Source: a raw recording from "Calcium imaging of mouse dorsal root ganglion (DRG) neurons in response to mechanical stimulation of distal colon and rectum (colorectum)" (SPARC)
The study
The authors image DRGs still connected to the colorectum ex vivo, apply mechanical stimuli (distension, mucosal shear) and chemical stimuli to the colorectum, and ask which sensory neurons respond and in which ganglia they lie.

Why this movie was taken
It is one of many recordings, collected by ganglion and stimulus, and was not chosen for what it shows. L1 DRG of a female mouse, 18.5 weeks, zymosan group; VGLUT2 sensory neurons express the calcium sensor GCaMP6f (brighter when calcium rises). Only a small share of a ganglion's neurons serve the colon. The stimulus, read from the file name, is fluid flow along the colorectal lining; onset times are not recorded. 'Lyr2' is not explained. Widefield. Top: fluorescence as deposited, reduced in size. Bottom: same field, aligned, each spot's rise over baseline relative to its surroundings (black none, white 4%), lightly smoothed; it hides field-wide changes, and focus shifts, movement, debris or dust can light it up. 175 frames, 0 to 34.8 s, one in 12 of 2100 kept, so brief events can be missed. Scale not recorded; the record's pixel size and frame rate do not fit this file.

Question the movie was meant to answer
Do any neurons in this ganglion change their calcium signal during mucosal shear, and if so, where and when?

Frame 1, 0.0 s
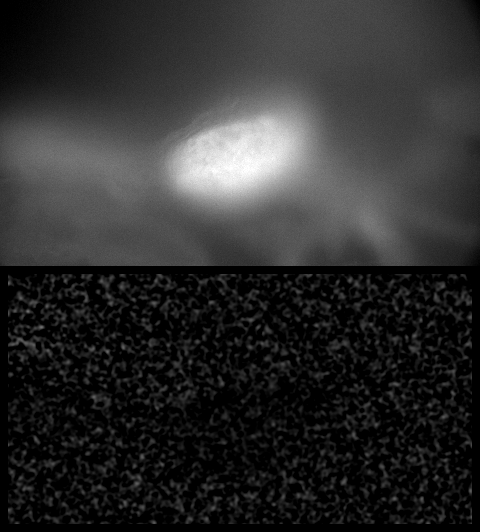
The L1 ganglion packs the cell bodies of many sensory neurons into one oval swelling, and each neuron sends one axon branch out to a target such as skin, muscle or viscera and another into the spinal cord. The VGLUT2 neurons carry GCaMP6f, so the ganglion glows well above the dimmer strands on either side, which are probably its nerve and root. Its mottled surface suggests packed somata, though out-of-focus light blurs most of them together.

In colonic afferents generally, flow over the lining can deform endings in or near the mucosa, open mechanically gated channels and trigger spikes. Spikes that reach the soma open voltage-gated calcium channels there, and GCaMP6f brightens within tens to hundreds of milliseconds and decays more slowly. Few L1 neurons serve the colon, so a response would probably be one or a few isolated somata. Zymosan, used to inflame or sensitise the colon, might lower their thresholds, but one recording cannot test that.

At this moment no neuron stands out from its neighbours: the map of rises shows only fine speckle, weakest over the ganglion, where more light means less relative noise. The glow itself is resting indicator fluorescence, not evidence of firing. Whether flow has begun is unknown.

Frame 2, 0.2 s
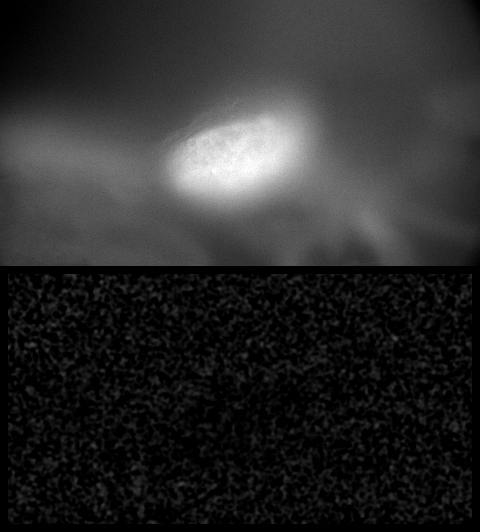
The ganglion's neurons stay at rest over this fifth of a second: no soma brightens above its neighbours, and the faint speckle in the map of rises rearranges at random instead of persisting in any cell-sized spot. GCaMP6f rises within tens to hundreds of milliseconds of a spike burst, so a neuron that had begun firing strongly just after the first frame could already show here, and none does.

This silence is weak evidence. A single spike in a soma may lift the signal by less than the speckle, particularly where light from out-of-focus neighbours dilutes it, and flow may not yet have reached the colonic lining. The slightly fainter speckle than before covers tissue and background alike, so it reflects recording noise, not neurons quietening. For now the frames offer a resting baseline against which a later, lasting rise in one soma can be judged.

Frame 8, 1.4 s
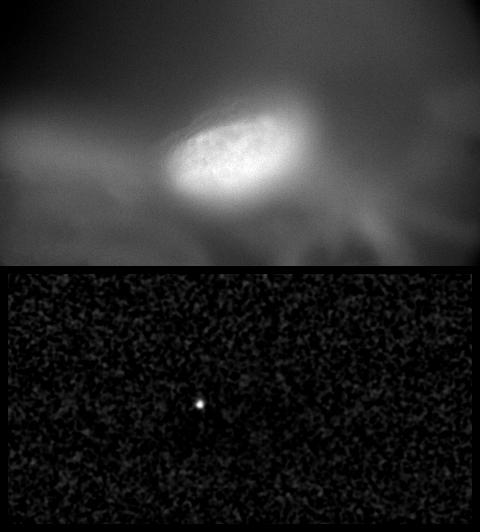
A single neuron near the edge of the ganglion has probably just fired, the first to stand out. It lies toward one end, among the sharply mottled somata. Its spot is barely above the speckle at 1.2 s, then reaches about the map's 4% ceiling by 1.4 s, so the true rise may be larger. The spot is compact and about soma-sized, and its neighbours stay dark, as expected if spikes opened voltage-gated calcium channels in one cell body. The true change in that cell is probably bigger still, since blurred light from other neurons inflates the baseline.

Tissue movement or a focus shift would more likely light up edges or several cells together; passing debris is less easily excluded until the spot stays put and decays like GCaMP6f. Whether shear drove this is open: flow onset is unknown, and a spontaneous burst, or input from a non-colonic target, would look the same.

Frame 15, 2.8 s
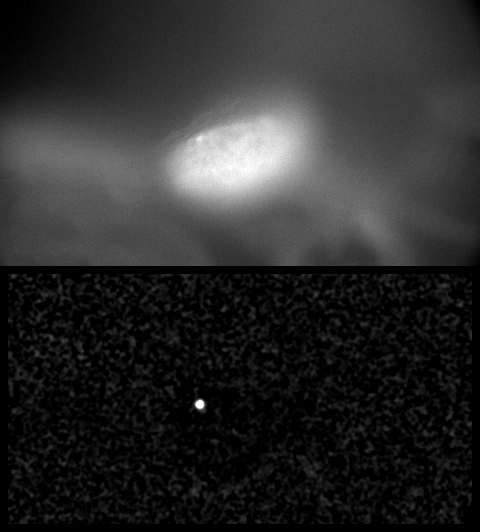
The same neuron has fired hard and is just past its calcium peak, which makes a real response much more likely than passing debris. In the plain fluorescence the soma climbs to about 16 to 17% above its surroundings at 2.0 s, stays near there until about 2.4 to 2.6 s, and is down to about 13% by 2.8 s. The map's spot stays fixed and saturated throughout, which hides this turn, although it begins to narrow.

In similar mouse DRG recordings with GCaMP6f, one spike usually lifts a soma by more than 3% and the signal is back at baseline within 1 to 2 s (PMC6513768). A rise several times larger, built up over about 0.6 s and held for about half a second, therefore suggests a burst of spikes, with calcium entering about as fast as it is removed while the top lasts. The number of spikes cannot be read off, because the size of the transient varies between cells and blurred light dilutes it.

No other neuron joins in; the faint lobe beside the cell is near noise level. One active soma fits sparse colonic innervation, but does not show that shear drove it.

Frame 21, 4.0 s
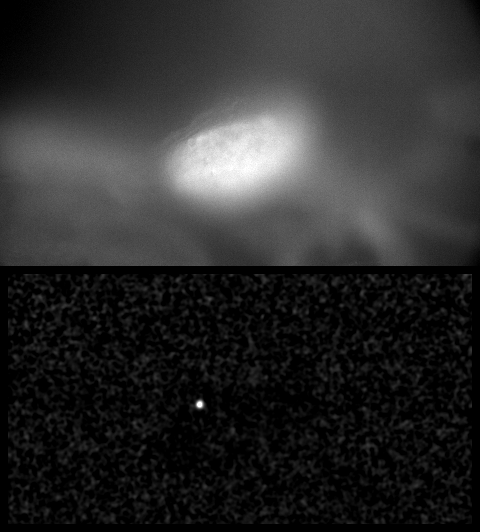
The active neuron is now clearing its calcium. Its saturated spot contracts steadily from 2.8 to 4.0 s without moving, and in the plain fluorescence the soma drops from about 13% to about 7% above its surroundings. The cell is not shrinking: as its signal falls, less of the blurred spot exceeds the map's ceiling. The centre is still at about 4% or more, so calcium has not returned to baseline.

A fast rise followed by a smooth, slower fall in one fixed soma is what GCaMP6f should show after spiking, and makes debris still less likely. Firing has probably slowed or stopped, letting membrane pumps and mitochondria outpace entry. The fall needs about 1.3 s to halve, so either clearance of a large load is slow or a few trailing spikes are still adding calcium. Adaptation to steady flow, a pause in flow or the end of a spontaneous burst would all look alike. No second neuron has joined in.

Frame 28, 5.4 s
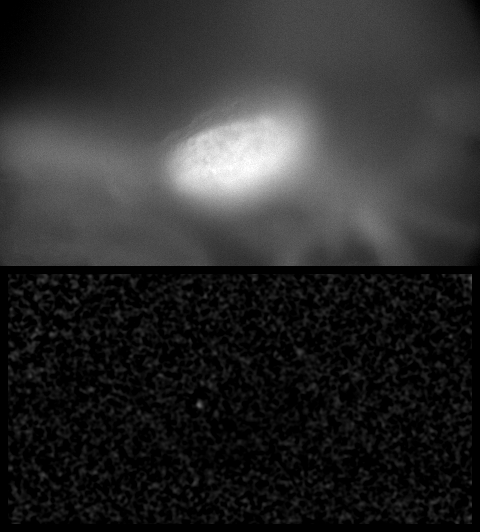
The active neuron has cleared most of its calcium load, and nothing suggests a second strong burst. Its signal drops below the map's 4% ceiling at about 4.4 s, so the decay can now be read directly: it falls to roughly 2% by 5.4 s, with no upward step and with smaller losses over the last few frames. A slowing fall is expected when pumps and mitochondria remove calcium at a rate that drops with the calcium left, although GCaMP6f's own unbinding also shapes the curve.

The signal roughly halves in about a second, if the labelled times hold. With clearance that slow, a burst lasting under a second, around the climb from 1.2 to 2.0 s, could have kept the map saturated until past 4 s, so prolonged firing is not needed. Occasional single spikes now could still go unseen. The neighbours remain silent, and whether shear triggered the burst is still open.

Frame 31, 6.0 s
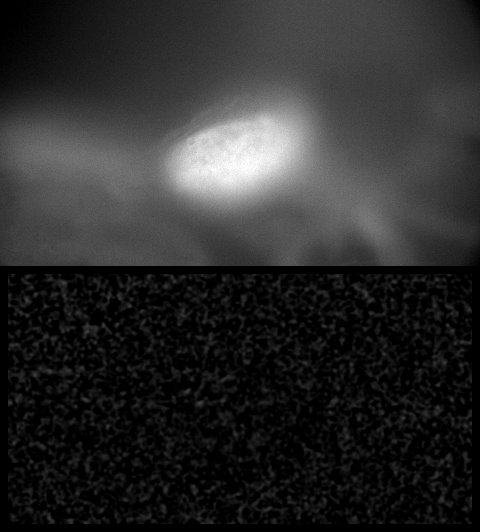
The active neuron has nearly finished clearing its calcium, and the ganglion has begun to move. The neuron's signal fades from roughly 2% at 5.4 s to about 1% at 6.0 s, barely above the speckle, with no upward step. This continues the earlier decay, as expected if pumps and mitochondria are still removing calcium while little new calcium enters. A small residue could hide in the noise.

Until about 5.2 s the ganglion lay still. It stirs at 5.4 s and jerks by about a sixth of a soma's width at 6.0 s. In companion recordings of this dataset with flow or distension, the ganglion also starts to move at about 5 to 7 s and settles at about 28 to 30 s, and under distension it moves in steps of about 5 s. The movement is therefore probably the pull of the stimulus passed along the attached tissue, although no flow signal is recorded.

If so, this neuron fired about 4 s before flow began, which makes a spontaneous burst, or input from elsewhere, likelier than a response to shear. The transient lasted about 5 s, mostly decay, and no neighbour has responded.

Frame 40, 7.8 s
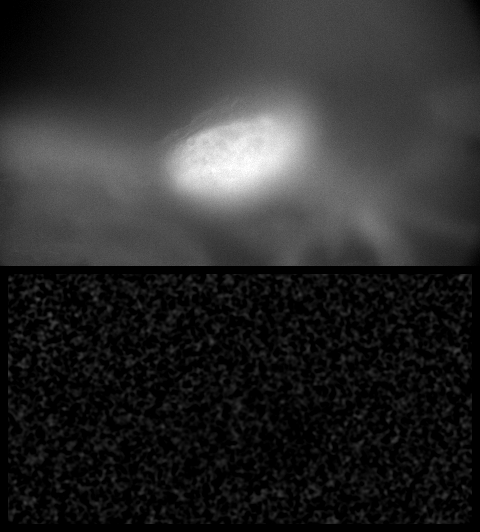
The active neuron has returned to baseline as far as this recording can tell. Its faint residue at 6.0 s sinks into the speckle by about 6.4 s and does not come back through 7.8 s. Halving about every second would leave only some 0.3% by now, too little to detect, so ordinary clearance of the earlier load is enough to explain the loss.

The ganglion keeps jerking, most clearly at 6.6 and 7.4 s, so the tissue is probably still being pulled by flow in the colon. The signal stays absent once this movement is allowed for, so a shift in position is not what hides it.

The cell has probably not fired another strong burst, though sparse single spikes could be missed. No other soma brightens in a spot that persists between frames. If the movement does mark flow, neither this neuron nor any other resolvable one gives a strong response to its first two seconds, and the early burst looks more like spontaneous activity than a response to flow onset.

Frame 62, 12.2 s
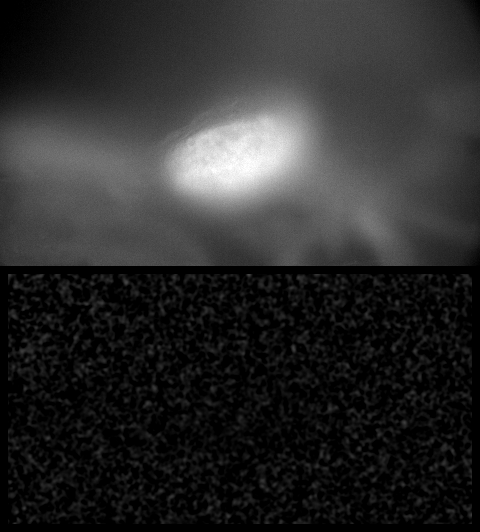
The ganglion's neurons stay quiet from 7.8 to 12.2 s while the tissue around them keeps moving: the neuron that fired earlier does not brighten again, and no other soma produces a spot that outlasts the shifting speckle. A burst like the first, visible for about 5 s, could hardly have been missed here, so that cell has probably not fired strongly again. Weak or single spikes could still be hidden in the noise.

The ganglion jerks at about 8.4, 9.4, 11.0 and 11.8 s, each time by less than before. If this is the pull of flow on the colon and its nerves, flow is under way and no resolvable neuron answers it strongly. The early cell then did not respond to the onset of movement, nor does it fire in step with the jerks, so adaptation is not needed to explain its silence. The resting glow of the ganglion looks unchanged, and the somata near its edge stay resolvable, so a loss of focus is unlikely to explain the quiet.

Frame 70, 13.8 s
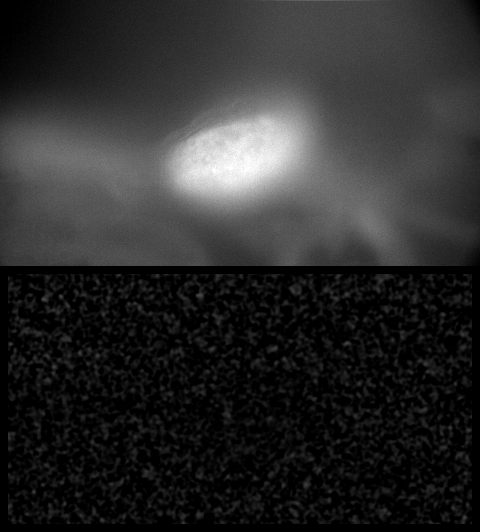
The ganglion's neurons remain quiet from 12.2 to 13.8 s. The cell that fired earlier stays at baseline, and no other soma forms a spot that holds its place from one frame to the next; the speckle is somewhat weaker over the ganglion than over cell-free background, so it reports noise and not calcium.

The early neuron has now been silent for about 7 s since its signal was lost, longer than its whole transient. Its calcium should be fully cleared by now, so leftover load is unlikely to mask a new burst, and a second strong one should show as plainly as the first. Inactivity is therefore the simplest reading, although isolated spikes could still go undetected. The jerks of the ganglion are dying down, with only a small one near 13.0 s, so the tissue is probably settling under a steadier pull. Flow times are not recorded, but the silence now spans most of the movement, which favours a chance burst before the stimulus over adaptation to it.

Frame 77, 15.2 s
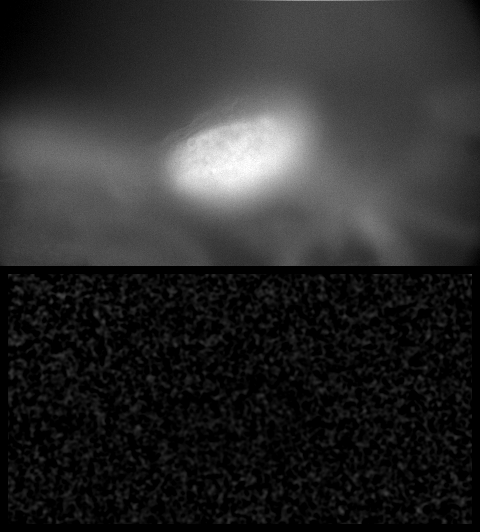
The ganglion's neurons show no detectable response from 13.8 to 15.2 s. The cell that fired early stays at baseline, and no other soma holds a spot from one frame to the next; what flickers in the map is no stronger over the ganglion than over cell-free background.

The ganglion has nearly stopped jerking and lies slightly away from where it began, as though held under a steady pull. The somata near its edge are as sharp as before, so blurring is an unlikely reason for the silence of cells there. Neurons deeper in the ganglion are less well tested, since their light spreads and mixes with that of their neighbours.

So far only one strong burst has appeared in about 15 s, and it came before the ganglion moved. That fits rare spontaneous firing better than a response to flow, if the movement does mark flow.

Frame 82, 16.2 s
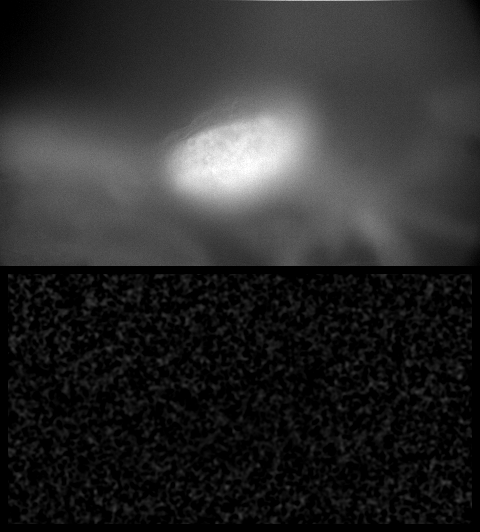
The ganglion's neurons stay quiet from 15.2 to 16.2 s, and the cell that fired early shows no second burst. One faint, roughly soma-sized patch over the ganglion hints at a rise around 15.8 to 16.0 s, but it barely exceeds the surrounding speckle and is gone by 16.2 s.

I would not count it as a response. The early neuron's signal took about a second to halve, so a comparable rise in another soma should have lingered over several frames. A very small, spike-evoked transient could still sink back into the noise this quickly, so a weak event is not excluded; a return at the same place would make it more credible.

The resting glow and the resolvable somata near the edge look unchanged, so loss of focus is an unlikely cause of the silence there. The ganglion still lies slightly away from its starting position, so flow has probably not stopped, though nothing records it directly.

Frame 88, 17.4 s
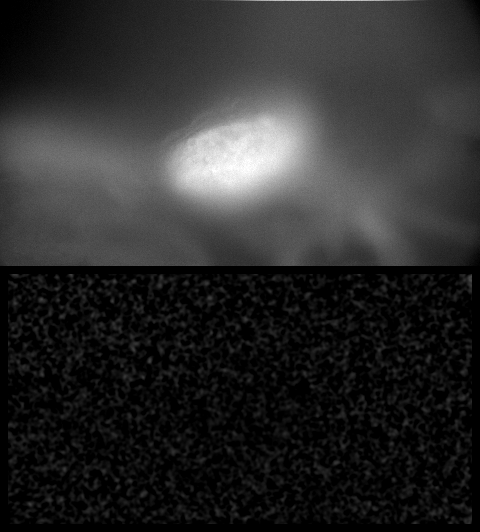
The ganglion's neurons stay quiet from 16.2 to 17.4 s. The cell that fired early remains at baseline, and no other soma holds a spot from one frame to the next; the speckle is again no stronger over the ganglion than over cell-free background. The faint patch suspected around 15.8 to 16.0 s does not return, which makes noise its likelier explanation, though one weak, unrepeated transient cannot be ruled out.

At the halfway point of the recording, one neuron has produced one strong burst, and about 11 s have passed since its signal was lost. The ganglion has been displaced for about 12 s. If that displacement marks flow, no resolvable neuron is strongly driven by either its onset or its steady phase, and the early burst was probably spontaneous or caused by some other input. If flow began earlier, without moving the ganglion, adaptation of that cell remains possible.

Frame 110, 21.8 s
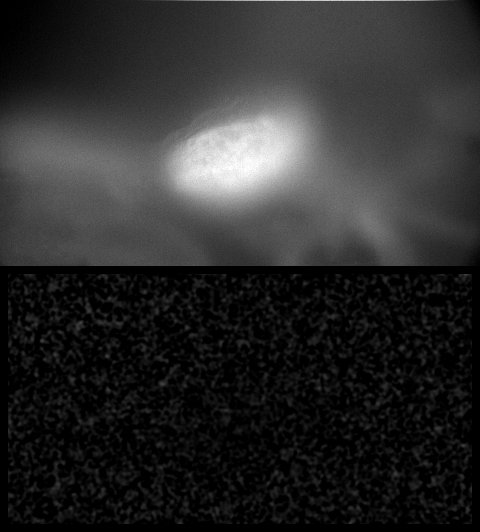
The ganglion's neurons stay quiet from 17.4 to 21.8 s. The early neuron does not fire a second strong burst, and no other soma holds a spot between frames; the strongest flickers lie over dim tissue and background outside the ganglion and vanish by the next view. A burst like the first would have lasted through several of these views, so the early cell has now gone about 15 s without one.

A quiet soma does not strictly mean a quiet axon. In DRG neurons generally, the soma sits on a side branch, and spikes can pass from periphery to spinal cord without fully invading it. Sparse or filtered firing from colonic endings could therefore leave too little somatic calcium to detect. With the ganglion nearly still but not back at its starting position, flow probably continues, so the silence fits a lack of strong shear-driven firing here better than an absence of flow.

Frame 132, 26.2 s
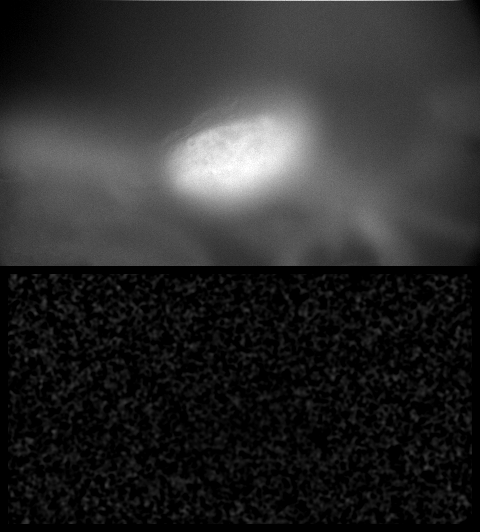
The ganglion's neurons stay quiet from 21.8 to 26.2 s. The early neuron does not fire a second strong burst, and no other soma holds a spot from one view to the next. The few slightly stronger flickers lie mostly over dim tissue outside the ganglion and do not persist. The early cell has now gone about 20 s without a detectable rise, roughly four times the length of its own transient, so leftover calcium cannot be hiding new activity.

The map of rises would miss a calcium increase shared by the whole ganglion, but the plain fluorescence shows no obvious brightening either, which argues against a large shared activation. A small one could still escape notice.

One burst in 26 s is too few to estimate a spontaneous rate. Because that burst came about 4 s before the ganglion first moved, a chance event now looks likelier than a brief, adapting response to flow.

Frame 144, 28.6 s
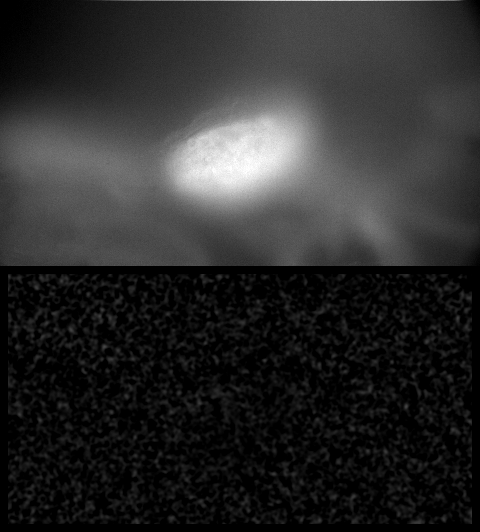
The early neuron may have fired weakly again near the end of the ganglion's movement. A compact spot appears at its position at about 27.0 s and lasts until about 27.6 s, with the soma about 1 to 2% above its surroundings in the plain fluorescence, before it sinks into the speckle. One or a few spikes could give a rise of this size and length. It is only just above noise and overlaps a small shift of the ganglion at 27.6 s, so I count it as possible; it does begin before that shift, and larger movements earlier left no such spot there.

The shift at 27.6 s takes the ganglion back toward, and slightly past, its starting position, and it then stays nearly still. In the companion recordings the ganglion likewise settles at about 28 to 30 s, so flow has probably just stopped.

A weak, diffuse patch recurs around the ganglion's blurrier end between about 26.6 and 28.2 s, without a compact outline or bright peak. A deep neuron firing weakly could look like this, but a slight shift would too, since brightness falls steeply there. Movement or noise is the safer reading, so I would not add a second responder.

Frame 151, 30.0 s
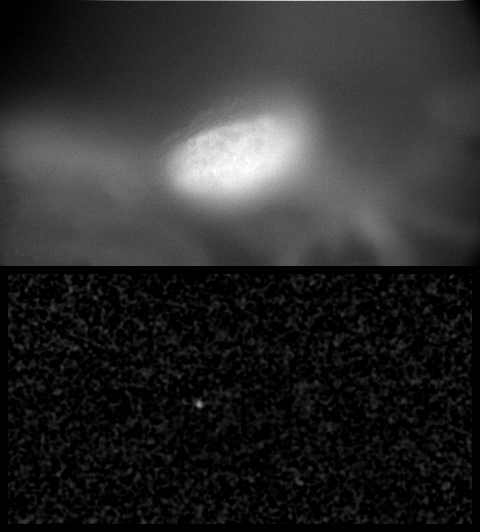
The neuron that fired early has most likely fired again, the first convincing event since its first burst. A compact, soma-sized spot becomes clear between 29.2 and 29.6 s, then holds its place at roughly 2% in the map through 30.0 s while its neighbours stay dark. It lies on the early neuron's position to within a small fraction of a soma's width, so a close neighbour is unlikely, though a cell directly above or below cannot be ruled out. A faint streak around the same place from 28.8 s could be a weak first calcium rise or slight movement.

In the plain fluorescence the soma reaches about 3.5% above its surroundings, about a fifth of its first rise. In the same cell that probably means fewer spikes. Holding steady for about 0.4 s could mean continued firing, or slow clearance just beginning.

The ganglion settled back at about 27.6 s, so this burst comes roughly 1.5 to 2 s after the probable end of flow. A cell that fires both before and after the movement, but not strongly during it, looks spontaneously active, although a delayed effect of flow stopping is possible. A smooth decay would make movement or debris less likely.

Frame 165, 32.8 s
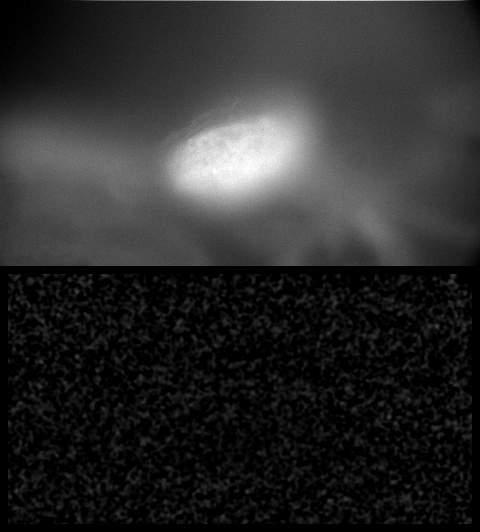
The neuron that fired near 29.5 s has cleared its calcium, which makes a real, smaller burst the best reading. Its spot stays in place while falling from about 2% at 30.0 s to a little over 1% at 30.4 s, lingers near 1% until about 31.2 s, and sinks into the speckle by about 31.6 s. Decay in one fixed soma is hard to explain by movement or debris, since the ganglion is nearly still, and it argues against the strong continued firing I left open at 30.0 s. The lingering step may be a few trailing spikes, but it is close to noise.

The signal halves in roughly half a second, somewhat faster than in the first transient. A smaller calcium load in the same cell could explain this, because it strains pumps and mitochondria less and reaches the noise sooner.

No other soma joins in, and the diffuse patch at the blurrier end fades without forming a peak. The two bursts, probably from one cell, lie on either side of the ganglion's movement, so sporadic firing fits them better than drive by steady flow.

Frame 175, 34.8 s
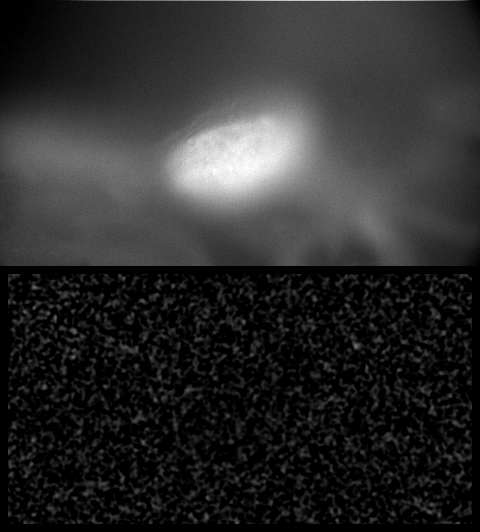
The ganglion's neurons end the recording quiet: no further burst appears, and no soma holds a compact spot from 32.8 to 34.8 s. A faint streak follows the ganglion's edge near the mottled somata at 33.8 s and fades within a few tenths of a second; the ganglion shifts slightly at the same moment, so movement explains it better than one firing cell. The stronger speckle at 34.8 s covers ganglion and cell-free background alike, so it is noise, not a late activation.

Over the whole movie, calcium rose convincingly only twice, near 1.3 and 29.5 s, almost certainly in the same soma, with one possible weak rise there near 27.3 s. No strong response appears between about 6 and 27 s, the time when the ganglion was moved, probably by flow. This argues against strong activation by shear among the neurons that can be resolved, and favours one sporadically active cell. Flow times are not recorded, only one trial is available, and weak or deep responses may have been missed.

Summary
Sensory neurons in the L1 ganglion carry signals from peripheral targets to the spinal cord. When spikes invade a soma, calcium enters through voltage-gated channels and GCaMP6f brightens; pumps and mitochondria then clear it. At 0.0 s no neuron stands out. One soma near the edge, toward one end, brightens from between 1.2 and 1.4 s, peaks about 16 to 17% above its surroundings at 2.0 to 2.4 s, and drops below the map's 4% ceiling at about 4.4 s. It falls to about 1% at 6.0 s and is lost in noise by about 6.4 s. This time course fits a spike burst followed by clearance.

The ganglion lies still until about 5.2 s, then jerks repeatedly from about 5.4 to 13 s, stays slightly displaced, and steps back at about 27.6 s. No convincing response appears during this movement. The same soma may rise weakly at 27.0 to 27.6 s, and clearly does so again, about a fifth as strongly, from 29.2 s, fading by about 31.6 s. The ganglion ends quiet, with no sign of widespread or sustained strong activation.

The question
The movie answers this partly. Calcium changes in one soma, at about 1.2 to 6.4 s (rise at 1.4 s, just past its peak at 2.8 s, decay at 4.0, 5.4 and 6.0 s) and again at about 29.2 to 31.6 s (30.0 s). The frames at 13.8 and 26.2 s show the quiet between.

It gives no support for shear as the cause, and some evidence against it. Flow times are not recorded, but companion flow and distension recordings show the ganglion moving over nearly the same period, from about 5 to 7 s until about 28 to 30 s, so the movement from 5.4 to 27.6 s is probably the pull of the stimulus. On that reading, the first burst began about 4 s before flow and the second about 1.5 to 2 s after it ended, with no strong firing between. Spontaneous firing is then the simplest explanation. Only one trial is available, the cell is not identified as colonic, and weak, deep or very brief responses could be missed.

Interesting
1. Both clear transients stayed in a single soma. In other work, inflammation or injury can increase coupling between DRG neurons, often through satellite glia, so neighbours activate together. None is visible here, with high confidence for strong events in resolvable cells only. Comparing paired activation in zymosan and control ganglia, with and without gap-junction blockers, would test this.

2. Two unequal bursts, about 28 s apart, came from what is almost certainly one cell, on either side of the probable flow period. Spontaneous calcium transients have been imaged in DRG neurons in a mouse model of inflammatory pain (PMC11017743), so sporadic firing in a zymosan animal is plausible, but one cell cannot link it to zymosan. Longer unstimulated recordings, with and without zymosan, and recorded flow times would separate spontaneous firing from a response to flow stopping.

3. The first signal needed about 4 s after its peak to reach baseline, and about a second to halve. In similar recordings GCaMP6f usually recovers within 1 to 2 s (PMC6513768). Large calcium load, slow clearance or trailing spikes could explain it; the faster fall after the smaller burst points to load or trailing spikes. Confidence is moderate, because the timing is uncertain. Recording spikes during imaging, then slowing mitochondrial uptake or membrane pumps, would distinguish these.

